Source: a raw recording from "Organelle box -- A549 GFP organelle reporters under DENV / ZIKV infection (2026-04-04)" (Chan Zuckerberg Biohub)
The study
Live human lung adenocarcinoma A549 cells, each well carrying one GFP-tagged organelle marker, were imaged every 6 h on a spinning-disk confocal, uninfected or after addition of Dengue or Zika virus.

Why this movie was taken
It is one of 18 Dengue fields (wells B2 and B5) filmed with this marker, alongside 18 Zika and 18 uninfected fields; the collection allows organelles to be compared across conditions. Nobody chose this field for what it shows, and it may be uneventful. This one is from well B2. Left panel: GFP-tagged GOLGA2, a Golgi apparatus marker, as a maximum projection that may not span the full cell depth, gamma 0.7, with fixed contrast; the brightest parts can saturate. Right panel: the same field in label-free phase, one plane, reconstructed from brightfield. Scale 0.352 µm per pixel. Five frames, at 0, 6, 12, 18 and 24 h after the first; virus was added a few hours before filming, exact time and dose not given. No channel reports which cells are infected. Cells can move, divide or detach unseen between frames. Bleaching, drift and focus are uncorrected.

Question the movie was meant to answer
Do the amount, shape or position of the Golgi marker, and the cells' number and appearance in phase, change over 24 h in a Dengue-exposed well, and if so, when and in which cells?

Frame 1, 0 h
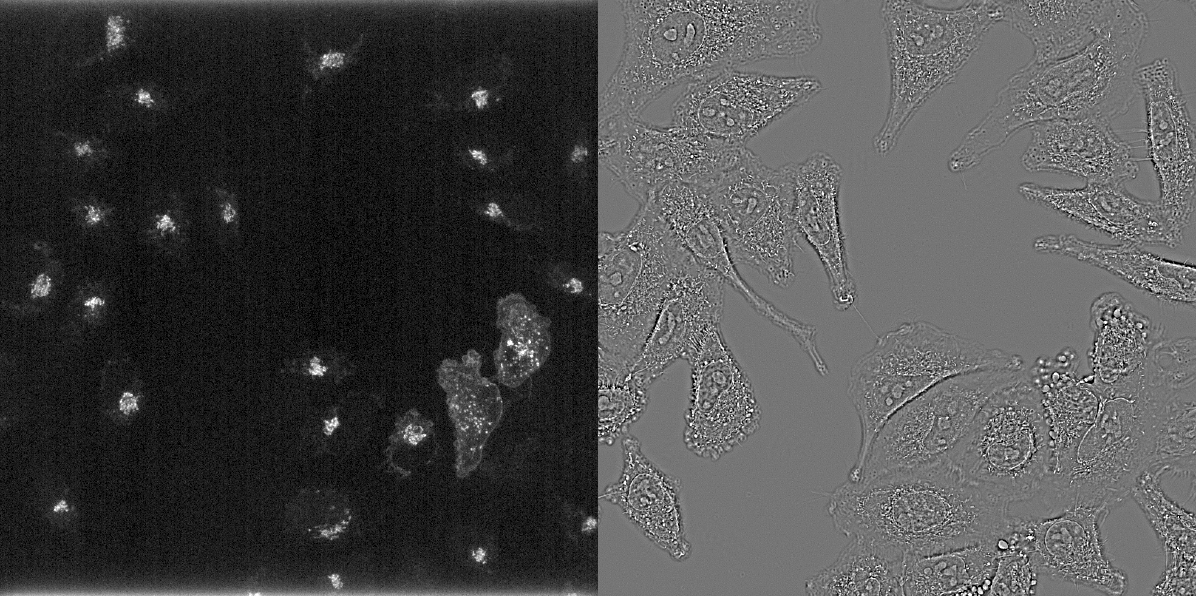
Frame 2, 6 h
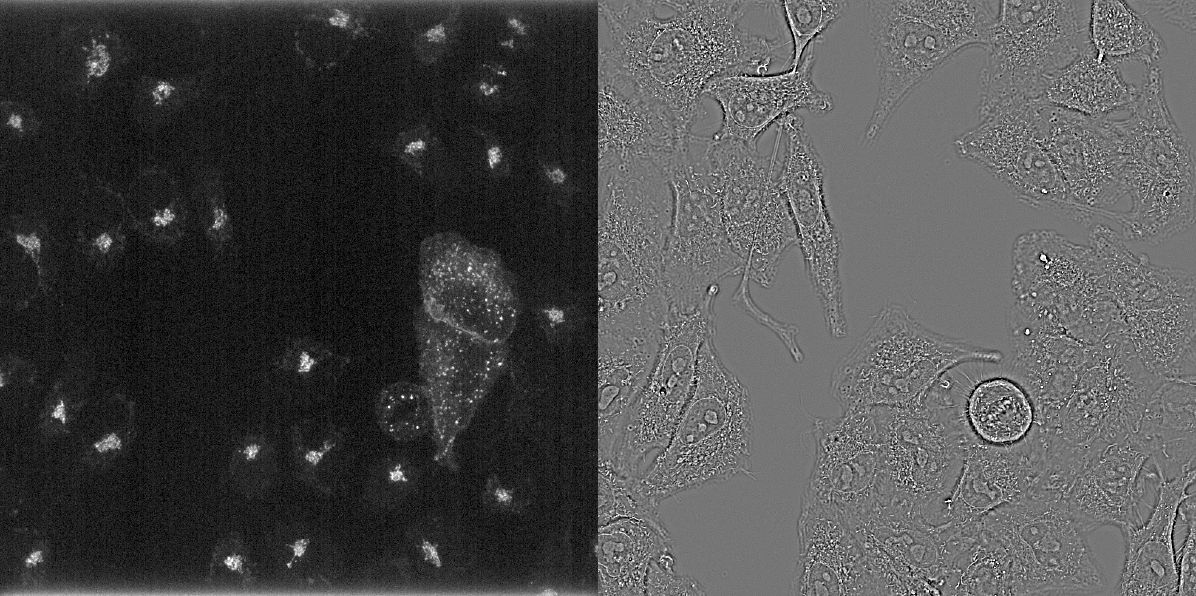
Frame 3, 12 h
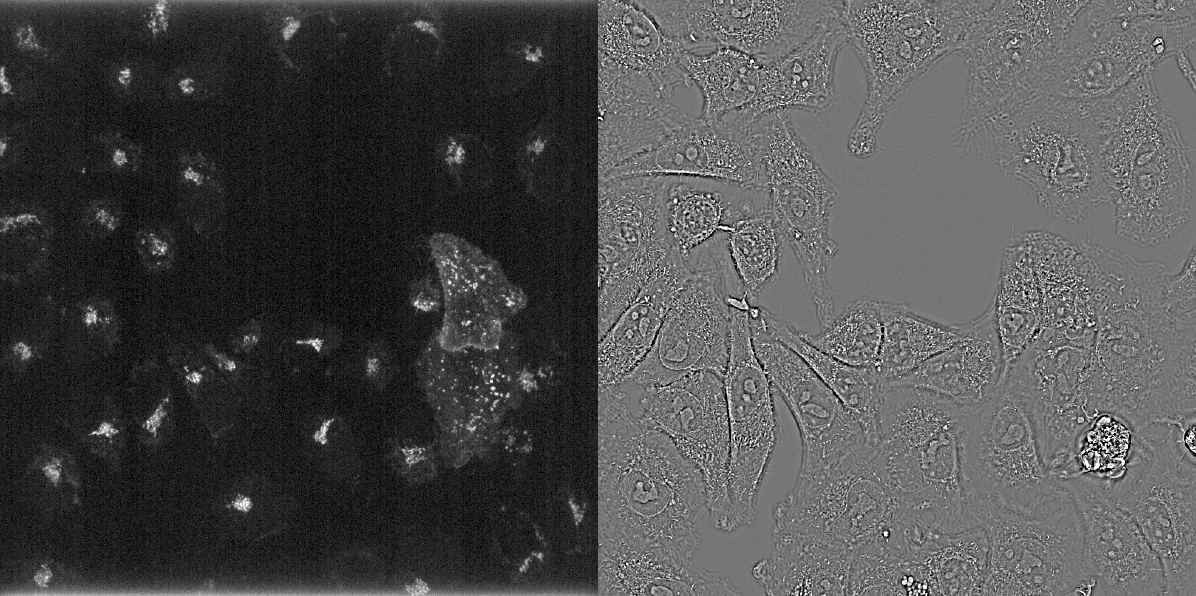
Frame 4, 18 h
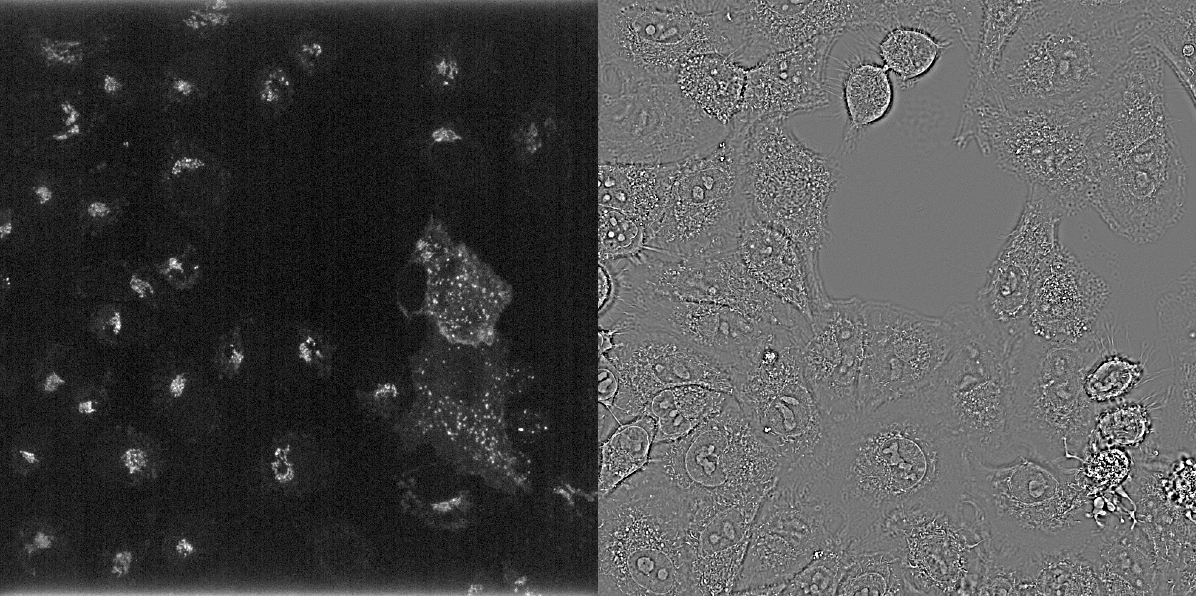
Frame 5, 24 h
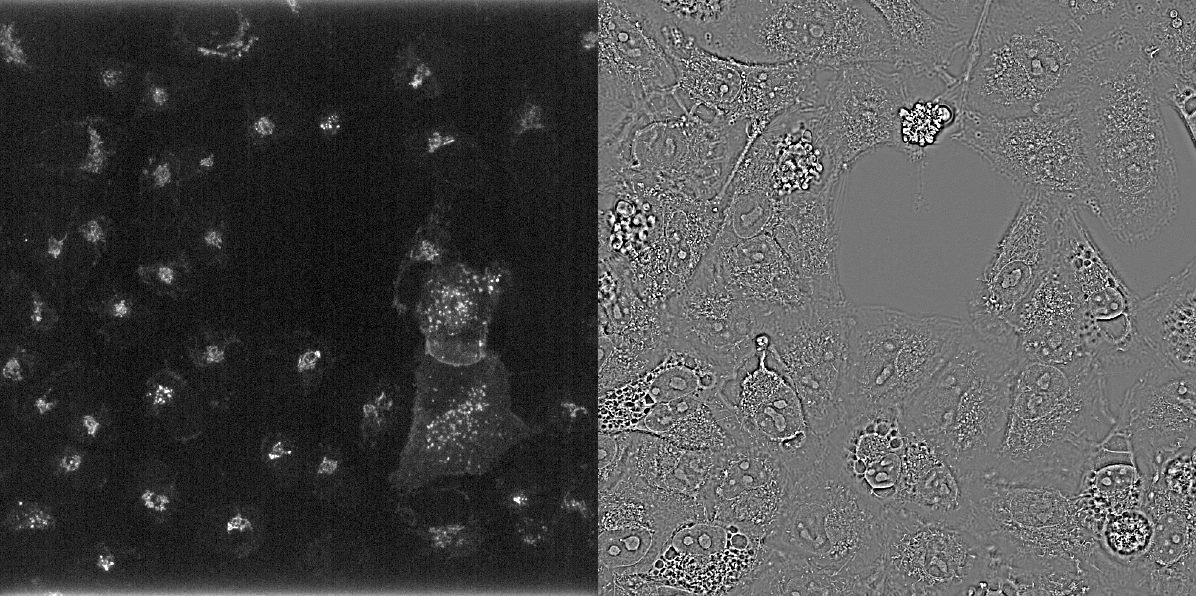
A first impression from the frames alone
Open Golgi at 18 h may mark the individual cells that are damaged by 24 h. Seen: the clearest ring-shaped GOLGA2 Golgi at 18 h lies in a flat cell that looks healthy in phase. At nearly the same place at 24 h is a cell packed with vacuoles. The open, patchy Golgi of a second flat cell below the gap is replaced, at nearly the same place, by the contracted cell with a tail. The notes report the population order (loosening, then vacuoles) but do not link it cell by cell. Inference: ribbon opening could be an early single-cell sign of later cytopathic change. Caution: about half of all Golgi are open at 18 h, so two matches could easily be chance, and identity is inferred from position across a 6 h gap.

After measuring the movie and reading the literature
Open Golgi not shown to predict cell damage
In dengue-exposed dishes the Golgi loosens across the population by 18 hours, but of eight cells that could be traced back from visible damage at 24 hours, five had had an open Golgi and three a compact one, about what chance would give, and one of the two matches first proposed joins two different cells.

The decisive tests, blind scoring of all 18 Dengue fields and dense filming with an infection marker, could not be run here. What could be run does not support the idea that an open Golgi at 18 h marks the cells damaged at 24 h.

The ring-shaped Golgi is real, and a vacuolated cell stands at its place at 24 h. But two touching cells, each with a smaller nucleus, are there then, and only one is vacuolated. The ring cell may have divided, or one cell moved in. Ribbon unlinking before mitosis is ordinary. The identity cannot be settled.

The second match is wrong. The contracted, tailed cell carries a distinctive small-plus-curved nucleolar pair already seen at 18 h in a different cell, and template matching links them in both directions. That cell's Golgi was among the most compact in the field, solidity 0.93.

Of 22 main-field cells traced by eye and unblinded, 2 of 12 open and 2 of 10 compact cells were damaged. Four more damaged cells came from the other three Dengue fields, three open and one compact; one of the open ones was already contracted at 18 h. In all, 5 of 8 damaged cells had been open, against 80 of 141 Dengue Golgi overall. That is slightly above the base rate, and too few cells to exclude a modest effect.

An automated pairing of 105 Golgi across four Dengue fields found no relation between 18 h solidity and 24 h phase roughness (rho 0.02, p = 0.84). One field ran against the claim (main, p = 0.01) and one leaned towards it (B2_0, p = 0.09). Roughness is a crude score that also catches flat cells beside corpses.

The population change holds. Median radius of gyration was equal at the start (2.14 and 2.18 µm) and larger in Dengue at 18 h (2.43 against 2.03) and 24 h (2.41 against 1.96). Dengue Golgi also dim, but thresholds relative to each Golgi's own brightness give the same result. P values count Golgi, not wells; there are two wells per condition and the two Dengue B2 fields may overlap. The maximum projection may miss depth, and a tilted or rounded cell changes apparent Golgi shape, so projection could produce or hide single rings or compact forms; it is a less likely cause of a shift seen in four fields.

The nearest paper opened already reports dispersed GM130 Golgi in fixed Dengue- and Zika-infected cells (PMC8648732). That the virus causes the changes here, and by what mechanism, is untested, as no channel marks infection.

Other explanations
(1) Golgi opening is a real early single-cell sign, about 12%. For: 5 of 8 traced damaged cells were open. Against: 3 of 8 were clearly compact; one open cell was already contracted at 18 h and another (0.797) is borderline; automated test null.
(2) For the ring cell only, about 35% and not exclusive: pre-mitotic ribbon unlinking. For: one large nucleus at 18 h, two smaller adjacent ones at 24 h; G2 unlinking is established. Against: no division was filmed; a neighbour could have moved in. The largest nucleus pair (152 + 221 = 373 µm²) exceeds the parent's 288, compatible with growth or flattening but not diagnostic.
(3) Dimming or a fixed threshold makes Golgi look open, under 5% for the population shift: thresholds set relative to each Golgi's own brightness (0.3, 0.4, 0.5) keep the Dengue excess at 18 and 24 h and none at 0 h. Focus and projection depth remain untested.

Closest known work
PMC8648732 (opened by keyword passages) is nearest: Dengue and Zika infection expand or disperse GM130 (GOLGA2) Golgi in BHK-21, Vero E6 and mosquito cells fixed at 48 h. Same: marker, virus, population-level loosening. Differs: fixed cells, other lines; passages read do not follow single cells to damage. Left as new here: only the live A549 timing of the population change, and a null test of the single-cell link. PMC9263219 (opened by passages): the Golgi ribbon is unlinked in G2, an ordinary source of open Golgi. Abstract only, not opened: PMC11627363 (H5 influenza fragments Golgi in A549), PMC7925091 (hepatitis C), PMC6992570 (HSV-1 Golgi stress and apoptosis). None of the seven searches' hits tests Golgi shape as a live single-cell predictor in flavivirus infection; that is not proof of absence.

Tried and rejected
Whole-frame phase registration gave implausible shifts of up to hundreds of pixels and was not used. Template matching worked both ways for the tailed cell and the vacuolated cell at (98,540), but failed for the ring cell and some controls. The hole score as a ring detector gives few hits, some of them in the bright diffuse GFP cells. A first by-eye table (1 of 11 open, 3 of 11 compact damaged, p = 0.59) misplaced the borderline cell at 0.797 and was replaced by measured values. Phase roughness is a crude damage score: it flags the four known main-field damaged cells (55 to 78) but also flat cells near corpses or with granular cytoplasm (about 50), so its null result is only supporting; among cells smooth at 18 h, roughness above 40, 45 or 50 gave open 19 of 37, 18 of 51, 15 of 59 and compact 8 of 20, 14 of 34, 12 of 40 (p = 0.58 to 0.65). Left out of the eye-traced table: telophase, edge and overexpressing cells, corpses, ambiguous lineages. A vacuolated DENV2_6 cell at 24 h near (270,100) and another near (150,330) could not be traced safely.

